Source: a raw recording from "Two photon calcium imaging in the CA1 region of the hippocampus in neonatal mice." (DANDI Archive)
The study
The authors image hippocampal CA1 by two-photon microscopy in awake, head-fixed mouse pups 5 to 12 days old, usually recording spontaneous movements at the same time, to ask how pyramidal cell and interneuron activity relates to movement and whether this changes with age.

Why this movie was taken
It is one of many sessions across ages and animals; this excerpt was not chosen for its content and may be uneventful. It shows the CA1 pyramidal cell layer of a postnatal day 5 GAD-Cre pup (191205_191210_1), unanaesthetised, with no stimulus. One grey panel shows GCaMP6s, virally expressed in pyramidal cells and interneurons; brightening reports calcium rises. The tdTomato channel marking interneurons is not shown, so cell types cannot be told apart by label. The 168 frames cover 0 to 59.36 s, about 0.36 s apart, each averaging 3 raw frames (8.44 Hz), so fast changes are blurred. Pixels are nominally 1 µm (field about 390 µm). Recorded movements: twitches at 7.8-8.9, 10.1, 24.1, 35.2 and 56.3 s; startle at 44.3 s. The authors motion-corrected it, but movement can still shift the focal plane. Edges are trimmed, smoothing is light, contrast is fixed, bleaching is uncorrected, and orientation may be rotated or mirrored.

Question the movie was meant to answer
Which cells change in fluorescence, when, and does this bear any relation to the pup's movements?

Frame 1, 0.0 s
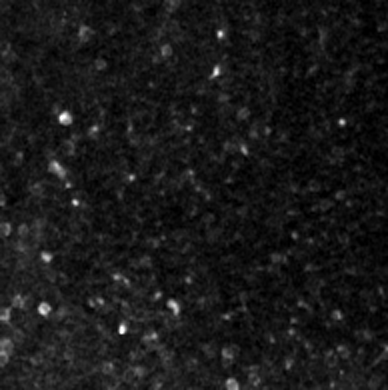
This is the CA1 pyramidal cell layer of a five-day-old pup, where immature pyramidal cells lie packed together among sparser GABAergic interneurons. When a neuron fires, voltage-gated channels admit calcium, which GCaMP6s binds; the sensor brightens within a few hundred milliseconds and fades over a second or more, so a burst of spikes outlasts several of these frames. Work in newborn rats suggests that muscle twitches send sensory feedback through entorhinal cortex to the hippocampus, where it helps trigger early synchronous bursts (PMC10217913, PMC11082381). The recording tests whether such bursts follow this pup's spontaneous twitches and startle, and which cells join.

At this moment, almost eight seconds before the first recorded twitch, the network is not silent: about two dozen cells or spots stand out clearly, and many faint rings lie between them. The brightest somata could be firing now or carrying calcium from spikes before the recording began. At least one in the close-up is a ring with a darker centre, as expected when GCaMP fills the cytoplasm but stays out of the nucleus. Smaller bright spots may be processes or the edges of cells lying mostly out of focus. One frame cannot separate active cells from those that simply express more sensor or hold high resting calcium, and without tdTomato none can be called an interneuron.

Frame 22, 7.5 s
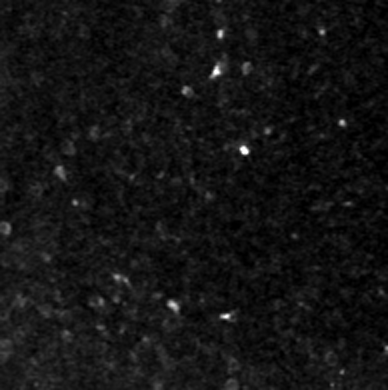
With no movement recorded, CA1 first settles and then keeps firing in single neurons or small groups that change from moment to moment. Two somata bright at the start dim within 1.4 s, and many fainter neighbours also fade, so the recording probably opened on the tail of earlier firing. A few other somata in the same region brighten at 2.5 s. By 3.6 s an elongated process flares together with a dimmer, soma-like body at its end, probably one neuron whose dendrite and soma share a calcium rise; it is nearly back to its starting level by 6.4 s.

As that region quietens, a few scattered cells elsewhere light up. The strongest, a compact soma, more than doubles in brightness by 6.8 s and is still bright at 7.5 s. That is a second before the twitch at 7.8 s, so feedback from that movement cannot explain it. Intrinsic excitability or local synaptic input could drive such firing. A few spots stay nearly constant throughout, suggesting strong sensor expression or high resting calcium rather than discrete bursts.

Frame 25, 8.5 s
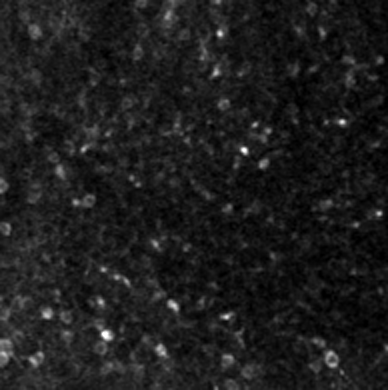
CA1 moves from scattered firing into a broad, staggered recruitment as the twitch begins. By 7.8 s a few faint somata have brightened, including two neighbours in the close-up; more join at 8.2 s, and by 8.5 s dozens are lit across the field, one strongly. Many are rings with dark nuclei, as expected of calcium rising in the cytoplasm, and short process-like segments brighten too.

The cells do not peak together: one of the first pair is already dimming while others still rise, and two somata lit before the twitch fade. This selective, stepwise change, with several steady spots staying in place, argues for neural activity over a simple focal shift, though motion may contribute.

Sensory feedback from the twitch, amplified by excitatory connections within the immature network, probably drives it. The slow sensor and frame averaging blur the onset, so one twitch cannot exclude coincidence or shared upstream drive.

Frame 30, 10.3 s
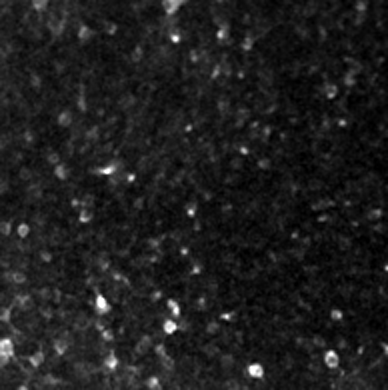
CA1 reaches a field-wide peak as the twitch ends, then begins to decay with membership turning over. The number of clearly lit cells and processes climbs from about 50 at 8.5 s to about 90 at 8.9-9.2 s, roughly 1.1-1.4 s after the twitch began, and falls back to about 55 by 10.3 s. Sensory feedback, amplified by local excitation, would fit this sequence. One ring-shaped neuron is intensely lit by 8.9-9.2 s with a thin process beside it, then dims until its dark nucleus shows again. An elongated, process-like structure and another soma flare at 9.2 s and stay bright, as calcium and the slow sensor would outlast a burst. One soma in the close-up is already bright by 9.2 s and strengthens abruptly at 10.3 s.

At 10.3 s, just after the 10.1 s twitch, several small bodies newly appear. Fresh sensory feedback is possible, but more cells are still dimming than brightening in this step, so lingering recurrent excitation or independent firing could also contribute. Neighbours change in opposite directions while other spots hold steady, which argues against a simple focal shift.

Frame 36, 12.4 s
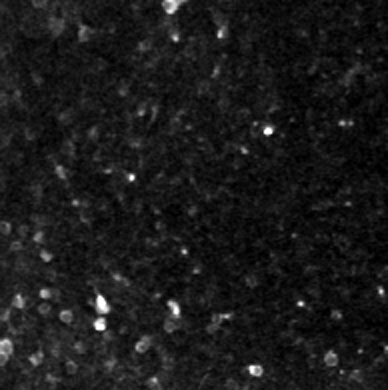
CA1 launches a second broad wave just after the 10.1 s twitch, then lets it decay while a smaller local set fires. At 10.7 s new cells brighten all over the field, and the number clearly lit climbs from about 55 to about 80. More of them than chance would give had also fired in the first burst, so the two twitches re-engage overlapping groups. The ring-shaped neuron of 8.9 s brightens again, and a pear-shaped neuron flares together with its tapering process, so soma and proximal dendrite probably share the calcium rise; it stays bright to 12.4 s, suggesting repeated spiking or slow calcium clearance. A nearby soma appears at 10.7 s, peaks around 11.0-11.4 s and fades. Sensory feedback within about half a second of the twitch is a good explanation for the wave, though recurrent rebound cannot be excluded.

From 11.4 s a soma beside the pear-shaped neuron climbs steadily to a strong signal, and several neighbouring rings emerge by 12.1-12.4 s. Elsewhere a small cell flares abruptly at 12.4 s. By then only about 40 cells are lit. Coming about two seconds after the twitch, these rises more likely reflect local recurrent or independent firing than direct sensory feedback, though delayed feedback remains possible.

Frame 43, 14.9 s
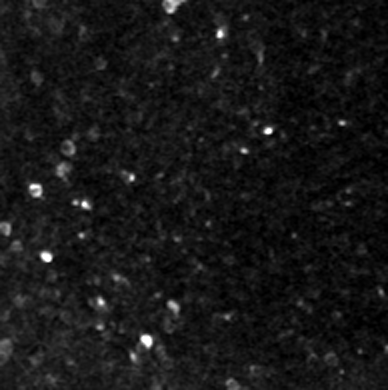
CA1 keeps firing without any recorded movement, and activity passes from one small set of neurons to another. The pear-shaped neuron, its neighbour and most of the rings around them fade over about two seconds, probably because firing slows and pumps clear calcium. Meanwhile, a soma that was moderately lit at 12.4 s jumps by 12.8 s and remains very bright to 14.9 s. That is long enough to suggest repeated spiking, though slow clearance could contribute.

Recruitment continues one cell at a time: two small bright bodies emerge by 14.2 s, a soma touching a dimmer ring flares at 14.6 s, and another ring lights abruptly at 14.9 s. Two neighbouring rings rise more gradually, and a thin process appears elsewhere from 13.5 s.

These separate onsets, three to five seconds after the last twitch, make direct sensory feedback unlikely and favour intrinsic or local synaptic drive. Several steady spots hold their place, arguing against a focal shift as the main cause.

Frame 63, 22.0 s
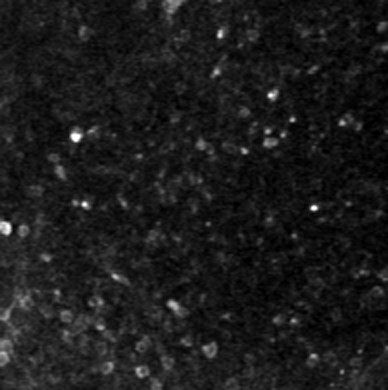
CA1 remains active through seven seconds without a recorded movement, first relaying firing between small groups and then recruiting more widely by 22.0 s. The strongly lit somata of 14.9 s fade at different rates: one is dim by 17.4 s, while another intensifies at 16.0 s and lasts past 17.4 s, probably because it fired for longer. A neighbour of a fading soma is bright at 16.0 s and nearly gone by 17.4 s.

New neurons take over: a soma and its attached process light together by 17.1 s, and a modest wave at 18.5-19.2 s brings in a ring-shaped pair and other rings. Another soma is bright at 19.5 s. A dim ring becomes very bright by 21.0 s, as an elongated process also brightens.

At 22.0 s, many dim rings and several scattered bright cells share raised calcium, two seconds before the next recorded twitch. Feedback from a recorded movement is therefore not needed for broader recruitment; internally generated synaptic drive is probable, though an unrecorded small movement is possible. A small focal shift may add rings, but some spots hold steady while distant somata flare individually.

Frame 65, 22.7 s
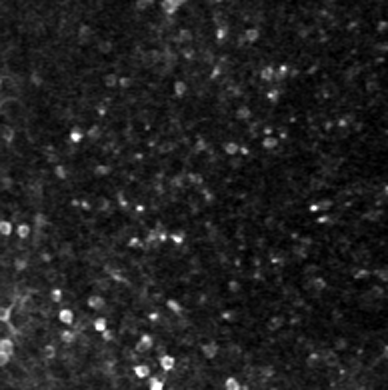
The broader recruitment suspected at 22.0 s grows into a population burst with no recorded movement, the next twitch being 1.4 s away. Several dim rings among the densely lit cells of the close-up brighten in place. Two are strong by 22.4 s, and others, including one beside a small cluster, follow by 22.7 s. In the middle of the field, a row of small bodies goes from faint to bright in that last step, and scattered rings appear far away.

This progressive filling of the same somata strengthens the case for real calcium rises. The earlier focal-shift explanation is weaker, because the elongated process and one large ring dim while other spots hold steady, though a slight shift could still reveal some new outlines.

Recruitment spread over about 0.7 s probably reflects shared synaptic drive, perhaps from CA3 or entorhinal cortex, amplified locally. In immature hippocampus, such bursts can arise without movement, but an undetected small movement remains possible.

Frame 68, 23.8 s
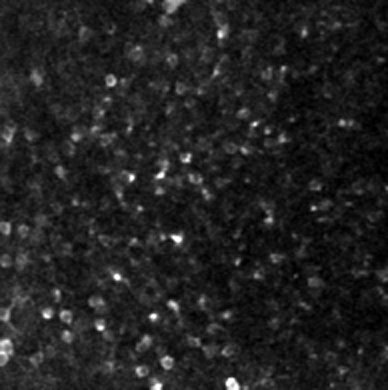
CA1 sustains its burst by exchanging members: the number of lit cells stays near its 22.7 s level and edges up, from about 85 to about 90, while roughly half of them change. Many cells lit at 22.7 s dim within a second, including a very bright soma and several rings among the densely lit cells, as expected when firing stops and calcium is cleared. Meanwhile a faint ring at the close-up's edge jumps by 23.1 s and stays lit, and another soma emerges beside the dimming rings by 23.5 s. A tapering structure, probably a process with its dimmer soma, appears at 23.5 s and strengthens by 23.8 s, when two nearby somata suddenly flare and a neighbouring ring brightens.

This rolling recruitment probably reflects continuing shared input rather than one synchronous volley. It comes just before the 24.1 s twitch, and frame averaging may reach the twitch's onset, but the cells already rising at 23.1-23.5 s cannot be responding to its feedback. Shared upstream drive, an unrecorded movement or coincidence remains possible. Widespread faint rings at 23.8 s might include a slight focal shift, though the strongest changes are cell-specific.

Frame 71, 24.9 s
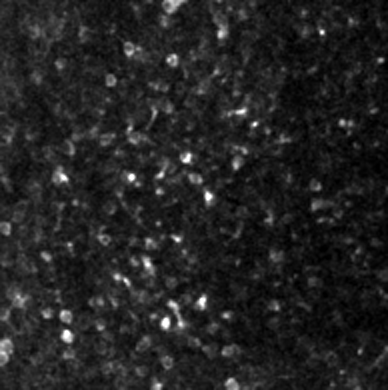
CA1's activity swells again around the 24.1 s twitch, reaching its broadest extent so far. The number of lit cells rises from about 90 at 23.8 s to about 115 at 24.9 s, with the largest step of new brightening at 24.9 s, well under a second after the twitch. At 24.2 s a faint ring sharpens around its dark nucleus, a soma at the close-up's edge begins to rise, and a distant pair of rings emerges. By 24.5 s other somata flare, and a short tapering structure lights along its length to a small swelling, probably a dendrite sharing its neuron's calcium rise. A small body beside it appears at 24.5 s and is very bright by 24.9 s, when another elongated cell joins. Meanwhile about half the cells lit at 23.8 s fade, so the group is refreshed as well as enlarged.

This added wave fits sensory feedback from the twitch arriving on a network that was already bursting, but continuing network drive could produce the same pattern. One bright spot dims as the segment beside it brightens, and thin processes appear elsewhere by 24.9 s; a slight focal shift may contribute there, though steady neighbours favour real activity in the strongest cells.

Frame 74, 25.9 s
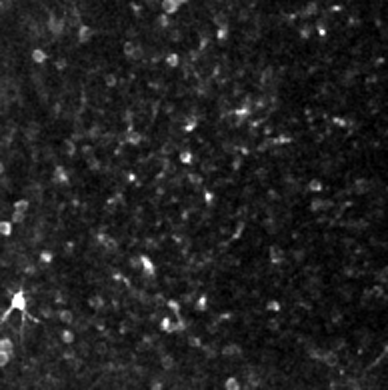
CA1 peaks here: about 125 cells and processes are lit at 25.2 s, a little over a second after the twitch and more than at any earlier moment, and by 25.9 s the number has dropped to about 90 as losses overtake gains. On this crest, one star-shaped neuron produces one of the strongest calcium rises so far. It had begun to brighten by 24.5 s, is a dim star at 24.9 s, a mottled soma at 25.2 s, and intensely bright with several radiating dendrites by 25.6 s, holding to 25.9 s. Calcium in both soma and dendrites suggests a spike burst, perhaps back-propagating into the dendrites, though strong synaptic input could add to it. The frames are too slow to show where it began. Its multipolar shape suggests an interneuron, but a pyramidal cell with basal dendrites remains possible.

Two touching ring-shaped neurons emerge one after the other at 25.2-25.6 s, an elongated soma sharpens and brightens, and a distant cell flares at 25.9 s. Several somata and the tapering dendrite lit earlier fade. Steady neighbours argue against a focal shift as the main cause. The big cell's first small rise follows the twitch within half a second and its main rise comes later, as early feedback followed by recurrent drive could produce; shared population input unrelated to the movement is also possible.

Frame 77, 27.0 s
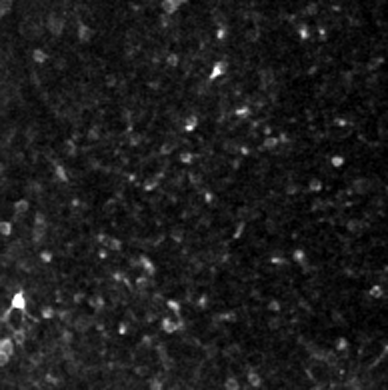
CA1's population burst subsides two to three seconds after the twitch, with about twice as many cells dimming as brightening at each step, and the number lit falls from about 90 to about 50. Firing has probably stopped in most of them while pumps clear calcium. The star-shaped neuron also begins to recover: its dendrites fade by 27.0 s but its soma stays intensely bright. Thin dendrites have more membrane per volume, so pumps may clear their calcium sooner. Continued firing could also sustain the soma, whose signal is too bright on this scale to show a modest fall.

As the elongated soma and many faint rings dim, a few new neurons join. A small body flares at 26.3 s and stays lit, as does a distant soma. Another cell appears at 26.7 s and is very bright by 27.0 s along with its tapering process, while a separate soma rises over the same two steps. Beside the star-shaped cell, a soma emerges only at 27.0 s.

These scattered late onsets, with no movement recorded, favour intrinsic or local synaptic drive over direct twitch feedback. The star-shaped cell lit up at the population's peak and stays bright while most cells decay, but that coincidence does not reveal whether it excites, inhibits or merely follows them.

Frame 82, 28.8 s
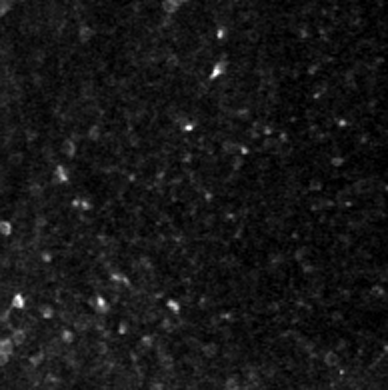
CA1 quietens as old activity decays faster than new neurons join. Across the field, many somata and faint rings lit at 27.0 s dim over the next second or so, with no movement recorded, leaving only about ten clearly lit. Firing has probably stopped in most of them while pumps clear calcium; several bright spots hold steady, so focus loss is an unlikely main cause.

The star-shaped neuron continues to recover: its thin dendrites largely vanish by 28.8 s, and its soma, which had been too bright for the display to resolve, visibly dims from about 27.7 s. Its later fall fits slower clearance in the larger compartment, but the display ceiling would also delay any visible somatic decline. The soma beside it jumps at 27.0-27.4 s, stays bright to 28.4 s, then fades, while a ring between its dendrites and the cells below brightens briefly. These neighbours could share input with it, but their lag of over a second makes direct synaptic triggering doubtful.

New recruitment is sparse: a small body lights beside a steady one at 28.4 s, and the pear-shaped neuron flares abruptly at 28.8 s. Such isolated onsets, over four seconds after the twitch, suggest intrinsic or local drive.

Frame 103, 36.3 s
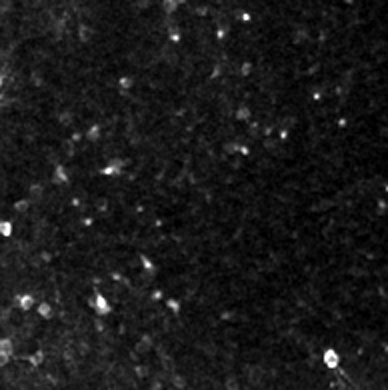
CA1 sinks into its quietest stretch so far, then re-engages in two separate waves, one before and one after the 35.2 s twitch. From 28.8 to 33.8 s, activity is mostly solitary: an elongated cell and a separate soma flare by 29.9 s and fade, and one compact soma is intensely lit at 32.7-33.8 s. Fewer than ten cells are clearly lit, as expected when firing slows and pumps clear calcium.

At 34.1 s faint rings and spots brighten abruptly across the field, and about 30 cells are lit by 34.5 s, among them a ring-shaped soma that becomes intense. This wave starts a second before the twitch and is already shrinking when the twitch arrives, so its feedback cannot have caused it; internal network drive is probable, and an unrecorded movement possible.

A second wave of about 35 cells builds from 35.5 s to 36.3 s. The pear-shaped neuron lights with its process, and the ring-shaped neuron that fired after the 7.8 s twitch, only a faint ring at 28.8 s, is now among the brightest, with thin processes beside it. Only some cells took part in both waves. The timing fits sensory feedback adding to an excitable network, though rebound from the first wave could also contribute. Steady spots make a focal shift an unlikely main cause.

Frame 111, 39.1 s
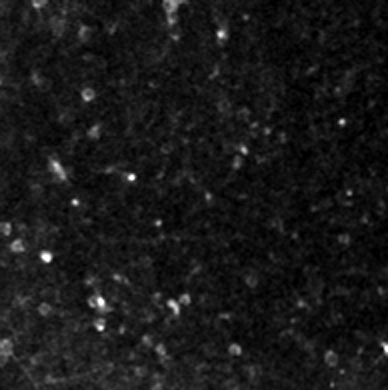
CA1 holds its post-twitch activity at a moderate level for almost three seconds by replacing neurons, with no movement recorded: 25 to 35 cells are lit throughout, and about as many brighten as dim. The brightest neuron of 36.3 s falls to a dim ring by 38.0 s as its thin process fades, and a nearby ring pair, the soma at the close-up's edge and a tapering cell also dim, probably as firing stops and calcium is cleared. The pear-shaped soma stays intense past 38.0 s, so it probably kept spiking.

Onsets are staggered: one small body jumps at 36.6 s, another at 37.3 s, and a faint ring becomes a solid bright soma at 37.7 s, holding to 39.1 s. A new ring beside it appears at 38.7 s; by 39.1 s two cells touching the pear-shaped soma and a separate small body light up. Such recruitment, up to four seconds after the twitch, favours local or intrinsic drive over direct feedback. One triangular cell fades, then a longer shape brightens there; an overlapping process or slight focal shift could explain that.

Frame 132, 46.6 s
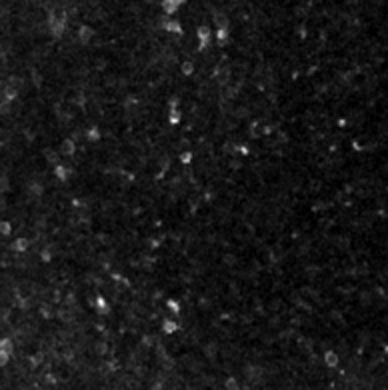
CA1 falls nearly silent before the startle, then recruits cells across the field within half a second of it. Most cells lit at 39.1 s dim by 41.6 s, probably as firing stops and calcium is cleared. Firing does not cease entirely: at 42.7 s a few scattered small bodies are lit, including one beside a steady spot, then fade. The compact soma that lit at 37.7 s stays intense to 42.7 s, suggesting sustained spiking, and has dimmed by 44.1 s, when only two or three cells stand out.

After the 44.3 s startle, faint rings and spots brighten together at 44.8 s, and 20 to 25 cells are lit from 45.1 to 46.2 s. The pear-shaped neuron rises in steps from 44.4 s and is bright by 45.5 s, so a cell recruited around earlier twitches joins again. By 46.6 s a different, distant set has joined, including a ring-shaped cell with a short process.

The quiet background makes this a clean movement-associated activation, but a modest one beside the response to the 7.8 s twitch, which also began from quiet. Startle feedback or arousal could drive it, with recurrent input spreading later onsets; one event alone cannot exclude coincidence. A focal shift may add faint rings, though steady spots hold.

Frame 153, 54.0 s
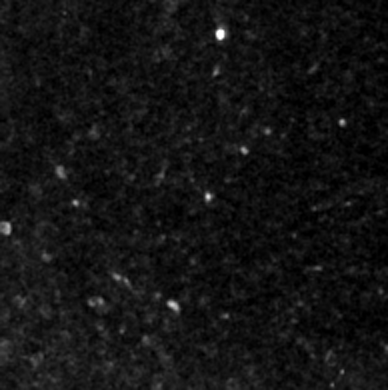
CA1's post-startle activation gives way to staggered firing and then near-quiet, with no movement recorded. Most somata lit at 46.6 s fade by 49.1 s. A compact soma at 47.3 s and a multipolar neuron with radiating dendrites at 47.6 s, about three seconds after the startle, become intensely bright within one frame each; both are much dimmer by 49.1 s, consistent with brief bursts followed by calcium clearance. The multipolar cell is not the earlier star-shaped neuron, which stays dim here, but a second branched neuron near it that also fired in the bursts around the 7.8 and 10.1 s twitches; shape alone does not make either an interneuron.

Different cells then take over in a small, diffuse wave that peaks near 52 s with some 20 cells lit. The soma at the close-up's edge jumps at 49.4 s and again at 50.8 s, suggesting two bursts, while several tapering cells flare at 50.5 s and a touching pair of somata strengthens at 51.2-51.5 s. Local synaptic or intrinsic drive probably sustains this, since direct startle feedback should have passed; lingering arousal is possible.

By 54.0 s most have dimmed, but one distant soma that jumped at 51.9 s is still intense, probably through continued spiking. Steady spots argue against focus loss, leaving a quiet baseline two seconds before the next twitch.

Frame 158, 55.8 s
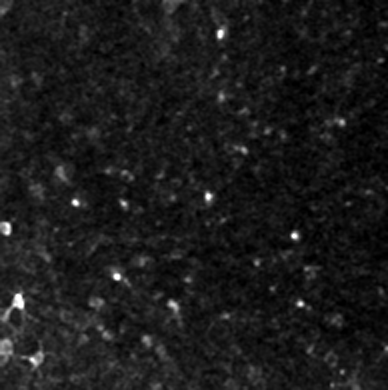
CA1 leaves its quiet baseline and recruits neurons one after another before the 56.3 s twitch, so feedback from that movement cannot be the cause. At 54.7 s the soma at the close-up's edge brightens sharply, a compact body flares beside a tapering segment, and a distant small cell lights up. The star-shaped neuron of 25.6 s fires again: faint at 54.7 s, it shows a bright soma with thin branches by 55.1 s and is intense by 55.5 s, with dendrites curving around a dark, cell-sized space, probably a neighbour with little sensor signal. Soma and dendrites share the rise, suggesting a spike burst, perhaps with strong synaptic input. The second branched neuron, which fired at 47.6 s, flares at 55.8 s, as does another distant soma. By then about 35 cells are lit, against four at 54.0 s.

The spread over about a second resembles the build-up before the 24.1 s twitch. Shared network drive is probable; common upstream drive to hippocampus and muscle, an undetected movement or coincidence remain possible. Some faint new outlines could be a slight focal shift, but the strong onsets are separate in time.

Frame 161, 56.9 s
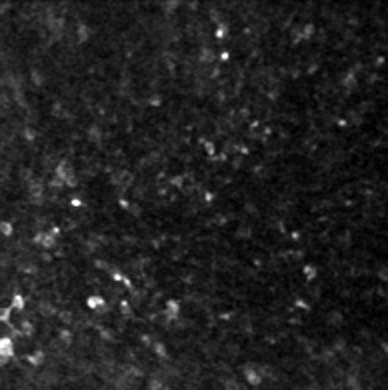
CA1's recruitment pauses at about 35 cells as the 56.3 s twitch arrives, then spreads quickly: more than twice as many sites brighten as dim at 56.5 s and 56.9 s, and about 60 cells are lit by 56.9 s. A small body lights at 56.2 s, in a frame too close to the movement to order. A dim ring-shaped neuron beside the pear-shaped cell brightens sharply at 56.5 s, becoming an intense crescent around its dark nucleus by 56.9 s, when the pear-shaped cell itself starts to rise. A ring-shaped soma below the star-shaped neuron also strengthens at 56.5 s, as rings emerge in mid-field. By 56.9 s another small body, a tapering segment and two distant cells have joined.

Meanwhile the star-shaped neuron and its branched neighbour weaken, probably as firing slows and calcium is cleared, and the soma at the close-up's edge keeps fading.

The acceleration fits twitch feedback adding to a network already active, but the earlier build-up could have continued to grow by itself. The star-shaped cell's dendrites seem to change outline because a separate branched process beside it brightens as the soma dims; this process also lit without the soma at 10.7 and 22.7 s. Steady landmarks favour real firing over a focal shift.

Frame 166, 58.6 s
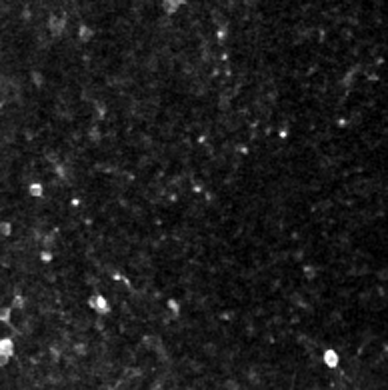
CA1's activation crests after the 56.3 s twitch and then collapses within a second. The number of lit cells climbs from about 60 at 56.9 s to nearly 100 at 57.6 s, about 1.3 s after the movement, and drops to about 35 by 58.6 s, much as happened after the 7.8 s twitch. The most forceful joiner is the ring-shaped neuron that also fired after the 7.8, 10.1 and 35.2 s twitches: barely raised at 57.2 s, it is an intense ring trailing a thin process by 57.6 s and looks solid from 57.9 to 58.6 s. Such a fast, sustained rise suggests a spike burst. Its nucleus may seem to fill because of calcium-driven signal there, spillover from bright cytoplasm or display saturation. Its return after several movements makes coincidence less likely, and its lag suggests indirect or recurrent drive.

Other neurons join separately: a ring emerges at 57.2 s and strengthens, a small soma climbs from 57.9 to 58.3 s, and a distant body flares at 58.6 s. The crescent of 56.9 s is one of two touching cells; it fades while the other, the pear-shaped neuron, intensifies.

Meanwhile the star-shaped neuron and many faint rings dim, probably as firing slows and calcium is cleared. Several compact spots hold their place, so wholesale focus loss is unlikely.

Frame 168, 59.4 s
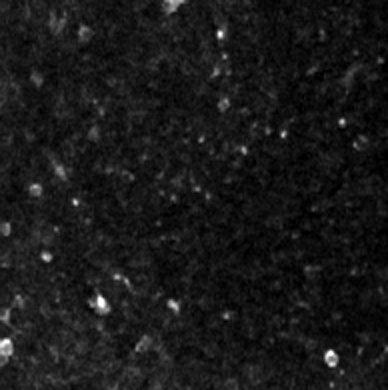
CA1 ends the recording with its post-twitch activity decaying and a few new neurons joining, about three seconds after the last recorded movement. The ring-shaped neuron that fired so forcefully is recovering: its process fades and its dark nucleus shows clearly by 59.4 s. That makes cytoplasmic spillover or display saturation the likelier reason it looked solid. Another ring-shaped neuron and the soma at the field's edge also dim over both steps, probably as firing slows and pumps clear calcium. The pear-shaped neuron stays intense while its touching partner weakens.

Three scattered rings emerge only at 59.4 s, probably through local or intrinsic drive, though several compact spots dim too, so a slight focal shift may contribute.

Over the minute, CA1 recruited many neurons within about a second of most recorded movements, most strikingly after the 7.8 s twitch, but it also launched broad waves a second or two before the twitches at 24.1, 35.2 and 56.3 s. Movement feedback probably adds to internally generated activity; so few events in one excerpt cannot separate the two.

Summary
Immature CA1 pyramidal cells and interneurons interact while receiving input from CA3, entorhinal cortex and, probably, sensory feedback from movement (in newborn rats, PMC10217913). Spikes admit calcium, which GCaMP6s reports and pumps then clear.

Here CA1 alternates between sparse firing, with a handful of cells lit, and broad waves lasting a few seconds. The first wave rose from about 6 to 90 lit cells during the 7.8-8.9 s twitch, and a second, overlapping one followed the 10.1 s twitch at 10.7 s. Sparse firing continued without movement. The largest wave began at 21.7-22.4 s, before the 24.1 s twitch, swelled again after it and peaked at about 125 cells at 25.2 s, when a star-shaped neuron was lighting its soma and dendrites. After a quiet stretch, a wave at 34.1-34.5 s preceded the 35.2 s twitch and another followed it at 36.3 s. The 44.3 s startle drew in 20-25 cells from near silence, starting by 44.8 s. The last wave built from 54.7 s, before the 56.3 s twitch, peaked near 100 cells at 57.6 s and decayed by 59.4 s.

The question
Largely answered for timing, not for cause. Ring-shaped somata, branched neurons and processes change while resting-bright landmarks stay within about 15%, so focus shift is not the main source; cell types cannot be assigned. New brightenings in the 1.1 s after a movement are about twice as frequent as when movement times are shifted around the recording, and under 1% of shifts do as well. The same doubling appears in another recording of this pup and in one of another five-day-old, where the 1.4 s before movements show no excess. In this excerpt the time before movements is also raised, because waves began at 22, 34.1 and 54.7 s without a recorded movement. Feedback therefore cannot explain everything, and one age cannot show developmental change.

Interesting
1. Broad waves preceded the 24.1, 35.2 and 56.3 s twitches by one to two seconds. Because other recordings show no such lead, independent network bursts or unrecorded small movements seem likelier than a regular upstream drive to hippocampus and muscle. Confidence is low. Faster imaging with nuchal and limb EMG across many twitches would test it.

2. The star-shaped neuron filled its soma and dendrites at 25.6-25.9 s and again at 55.5 s, both times during a population wave; it also fired more weakly at 12.1 and 17.1 s. I am fairly confident these are spike bursts. Its dendrites dimmed before its soma, but display saturation could hide somatic decay. Unsaturated traces, tdTomato identification and targeted patch recording could resolve its identity and role.

3. Some neurons return after movements. One ring-shaped cell brightened after five of the six, all except the 24.1 s twitch, and a pear-shaped neighbour repeatedly did too, though it also fired alone at 18.8 and 28.8 s. About twelve sites responded to three or more movements, where one or two would be expected by chance. By contrast, the 22-23.5 s wave shares no more cells with the 7.8 s response than chance predicts. Immature CA1 may hold a movement-responsive subset alongside other groups. Confidence is moderate for the recurrence, low for a fixed subset; longer recordings with more movements would test it.

